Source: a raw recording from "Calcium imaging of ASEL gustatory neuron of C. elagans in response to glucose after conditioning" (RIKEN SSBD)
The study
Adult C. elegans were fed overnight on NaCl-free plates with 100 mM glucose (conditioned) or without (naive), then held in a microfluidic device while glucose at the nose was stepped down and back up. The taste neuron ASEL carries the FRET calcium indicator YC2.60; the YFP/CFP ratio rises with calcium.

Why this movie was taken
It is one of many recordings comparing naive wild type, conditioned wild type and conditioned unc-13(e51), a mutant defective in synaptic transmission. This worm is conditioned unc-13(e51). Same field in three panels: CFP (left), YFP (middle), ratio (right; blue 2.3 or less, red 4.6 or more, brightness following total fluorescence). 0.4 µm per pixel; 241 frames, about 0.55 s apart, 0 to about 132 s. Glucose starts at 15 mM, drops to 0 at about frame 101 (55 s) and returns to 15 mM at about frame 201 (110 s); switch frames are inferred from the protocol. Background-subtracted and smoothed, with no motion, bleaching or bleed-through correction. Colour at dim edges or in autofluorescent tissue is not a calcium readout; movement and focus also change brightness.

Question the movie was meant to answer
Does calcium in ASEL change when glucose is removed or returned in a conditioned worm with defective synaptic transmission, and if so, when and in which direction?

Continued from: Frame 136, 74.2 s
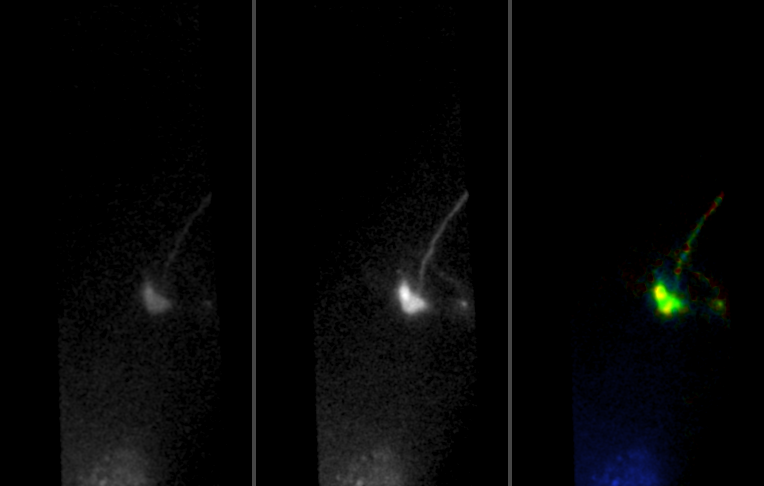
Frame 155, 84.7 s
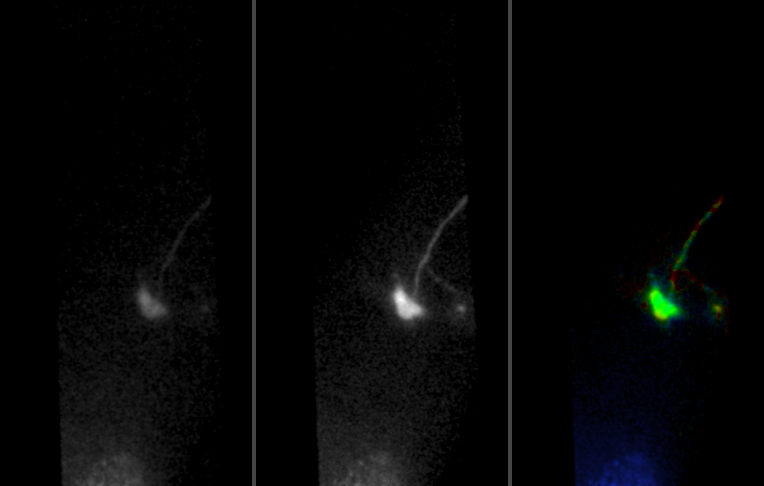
ASEL's calcium probably stays raised for several more seconds, then returns to about its pre-switch level, all with glucose still at 0 mM. The soma ratio edges up to almost 3.9 near 76 s and holds around 3.8, with small dips, until about 82 s. It then falls to about mid-scale by 83.4 s and stays there through 84.7 s. The levelling at 74.2 s was therefore the start of a shoulder below the 68.8 s peak, and the whole elevation lasts a little over 20 s.

Calcium entry probably stayed slightly ahead of its earlier level during the shoulder, then dropped as channels closed and pumps and exchangers caught up. The soma stays nearly still until about 83 s, and most of the fall precedes its backward shift by 84.7 s, which favours calcium over movement. If glucose removal drove this elevation, it ended long before the stimulus did. In other conditioned unc-13 worms the rise after removal either persists for most of the glucose-free period or ends within about 10 s, so duration alone cannot identify the cause here.

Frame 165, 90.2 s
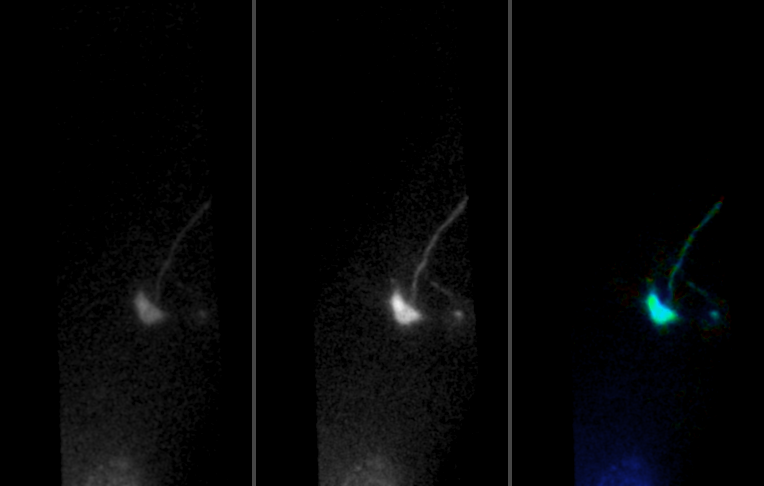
ASEL's calcium probably falls below its pre-switch level about 33 s after the nominal glucose removal, with glucose still at 0 mM and its return about 20 s away. The soma ratio holds near mid-scale through 87.5 s, drops across the whole soma by 88.5 s, then edges down to the lower-middle of the scale by 90.2 s. The presumed axon spot and visible dendrite also read lower, although they are dim. Calcium entry has probably decreased, perhaps as ASEL repolarised, so pumps and exchangers pull calcium below the level reached after the candidate response.

This could be an undershoot or adaptation after that response, but the drop resembles the spontaneous one at 22 to 24 s, so removal need not have caused it. The soma and axon spot shift slightly backward, largely before the main fall, so movement explains it less well. Steady bleaching would not give so abrupt a step. If this low level persists, it becomes the reference for glucose return.

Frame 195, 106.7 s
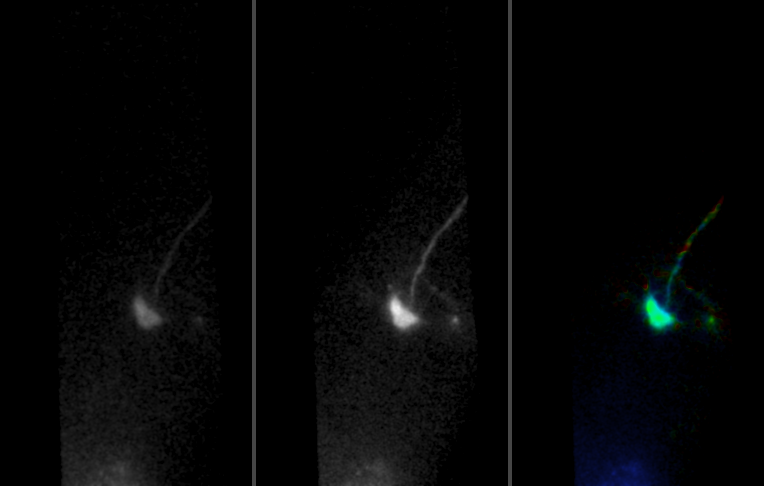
ASEL's calcium probably swings up and down twice while glucose stays at 0 mM, so these are spontaneous fluctuations or late activity after removal, not a response to glucose return, which is still about 3 s away. The soma ratio slips on from 90.2 s to a low near 92 s, recovers to a little below mid-scale by 95.7 s, then falls to an equally deep low at about 100 to 101 s. It rises again to a little below mid-scale by 104 s and is lower once more by 106.7 s. The whole soma changes each time and shifts only slightly backward, while the posterior tissue keeps its low ratio. CFP brightens at each low and dims at each recovery, so movement or bleaching explains the reversals poorly.

ASEL's membrane potential probably wavers, alternately favouring calcium entry and extrusion, perhaps through its own channels given impaired vesicle release. Another conditioned unc-13 worm of this set also shows repeated transients in 0 mM glucose, larger than these. Both crests here stay below the pre-switch level of about 3.5, so average calcium has drifted down. A return response must now stand out from an unstable baseline.

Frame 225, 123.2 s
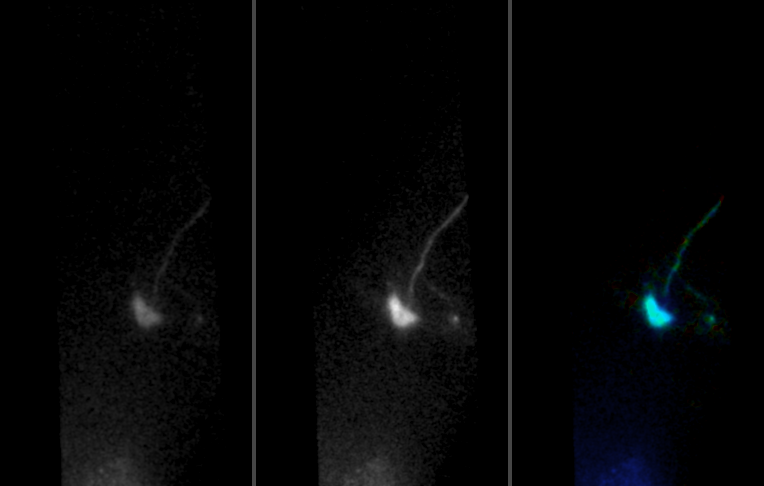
ASEL's calcium probably continues its irregular swings through glucose return, with no distinct response to the step back to 15 mM at about 110 s. The soma ratio has already fallen to a low by 108 s, recovers slightly, and dips to about 2.8 near 111 s. It climbs in steps to a little below mid-scale by 118 s, turns uneven at 120.5 s and is low across the soma again by 123.2 s. The soma hardly moves. Over the interval YFP dims by several percent while CFP ends almost unchanged, so some YFP bleaching or focus loss may add to the lower ratio.

The rise after return is no larger than earlier swings, and the lows are unevenly spaced, so they give no evidence of a rhythm. In four other worms of this set, where the ratio was still raised at this stage, it falls through the return to near or below its pre-removal level within about 10 to 15 s. In one of them the fall begins several seconds before the nominal return. Here there is little elevated calcium left to remove, so a weak suppressing response could be hidden within the swings.

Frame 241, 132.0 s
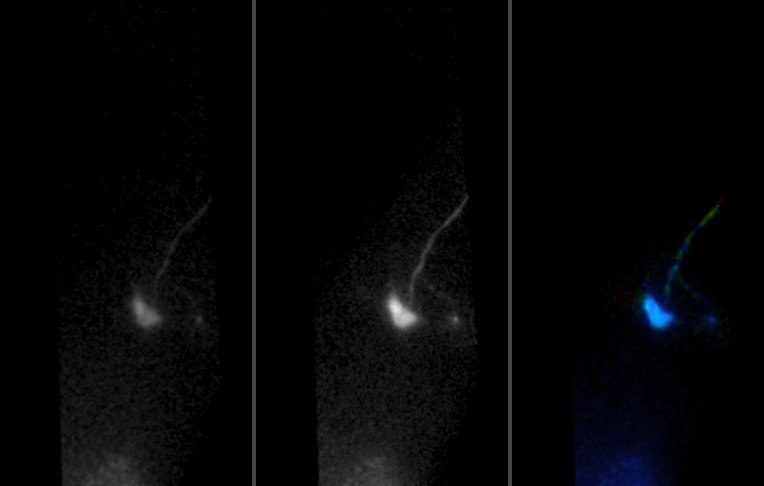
ASEL's calcium probably falls to its lowest level of the recording about 18 to 22 s after glucose return, at 15 mM glucose. The soma ratio wavers near 3.0 until about 126 s, then declines across the whole cell to about 2.6 by 129 s and stays there through 132.0 s. CFP brightens by about a tenth while YFP dims slightly, as expected of less FRET, and the soma hardly moves, so displacement explains this poorly. At similar CFP brightness YFP is several percent dimmer than earlier, so some bleaching may deepen the low, but not produce its abrupt start. Calcium entry has probably dropped, letting pumps and exchangers dominate.

Other worms of this set also end below their pre-removal ratio after glucose returns, so the direction fits suppression by glucose. Their fall follows the return more closely and smoothly, however, and this one could be another spontaneous swing.

Overall, this ASEL shows neither the prompt, large rise after removal seen in the other worms nor a clear response to return. Its slow transient peaking about 14 s after removal is at best a weak, delayed response. Since other unc-13 worms respond promptly, impaired vesicle release does not by itself explain the difference.

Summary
ASEL senses chemicals through a cilium at the nose. Depolarisation lets calcium enter, pumps and exchangers remove it, and YC2.60's YFP/CFP ratio reports the balance, here with vesicle release impaired by unc-13.

In 15 mM glucose, ASEL's ratio began high (4.1 at 0.0 s) and fell to 3.2 within about 4.5 s. It then fluctuated, with a slow crest near 18 s, a drop at 22 to 24 s, recovery to mid-scale by 37.4 s and a small transient near 41 s, before settling near 3.5. A dip began just before the nominal removal (55 s) and bottomed near 57 to 58 s. Calcium then probably rose to a peak of about 4.1 near 68.8 s, eased to a shoulder near 3.8 that lasted until about 82 s, and was back near its pre-switch level by 83 to 84 s. Swings continued around a lower average, with lows near 92 and 101 s. After the nominal return (110 s) ASEL dipped near 111 s, recovered partly by 118 s, and fell to its lowest level, about 2.6, by 129 to 132.0 s. Most large changes involved the whole soma and did not track displacement.

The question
Removal evoked no prompt calcium rise in this worm. In five other recordings of the set (naive and conditioned wild type, three conditioned unc-13) the ratio rises within about 1 s of the same switch, is up 35 to 65% by 56.1 s and peaks 53 to 111% above its pre-switch level. Here it was 11% below at 56.1 s, began to climb only after about 58 s and peaked 17% above at 68.8 s. That late rise could be a weak, delayed response, but spontaneous swings before the switch were nearly as large and as fast.

Return evoked no clear rise. The ratio was already low before the switch, and the fall at 126 to 129 s could be delayed suppression, as its direction matches the other worms, or a spontaneous swing, with some bleaching.

The other unc-13 worms show that a removal response does not require normal UNC-13-dependent release, in line with salt responses of ASE neurons in unc-13 mutants (PMC6401061). This movie alone would not show it. Why this cell failed to respond promptly is open: a desensitised or already active cell, a poorly exposed cilium and faulty fluid exchange are all possible.

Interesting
1. ASEL fails to give the prompt rise seen in other worms, and its ratio is higher (about 3.5 against 1.9 to 3.05) before removal. The cell may already be active in 15 mM glucose and partly refractory, or its nose may not have seen the full step. I am sure of the missing prompt rise, unsure of the reason. A dye marking fluid exchange, repeated steps in the same worm and a salt step as a positive control would separate these.

2. ASEL's calcium swings over several seconds without a glucose step (22 to 45 s, 88 to 107 s). This could be intrinsic channel activity, or input through gap junctions or neuropeptides. I am fairly sure of the swings, unsure of the source. The L-type channel EGL-19 is one candidate, since it supports regenerative depolarisation in ASEL (PMC6401061). Constant-glucose recordings in unc-13, unc-31, innexin and egl-19 mutants would test this.

3. ASEL's ratio starts high and falls within about 4.5 s, mostly because CFP brightens. Calcium may be recovering from handling or light onset. Simple YFP bleaching is unlikely, and not every worm shows the fall, but a light-induced CFP change could contribute. Confidence in the calcium reading is moderate to low. Restarting illumination after darkness, in wild type, lite-1 and worms with a calcium-insensitive FRET control, would separate these.

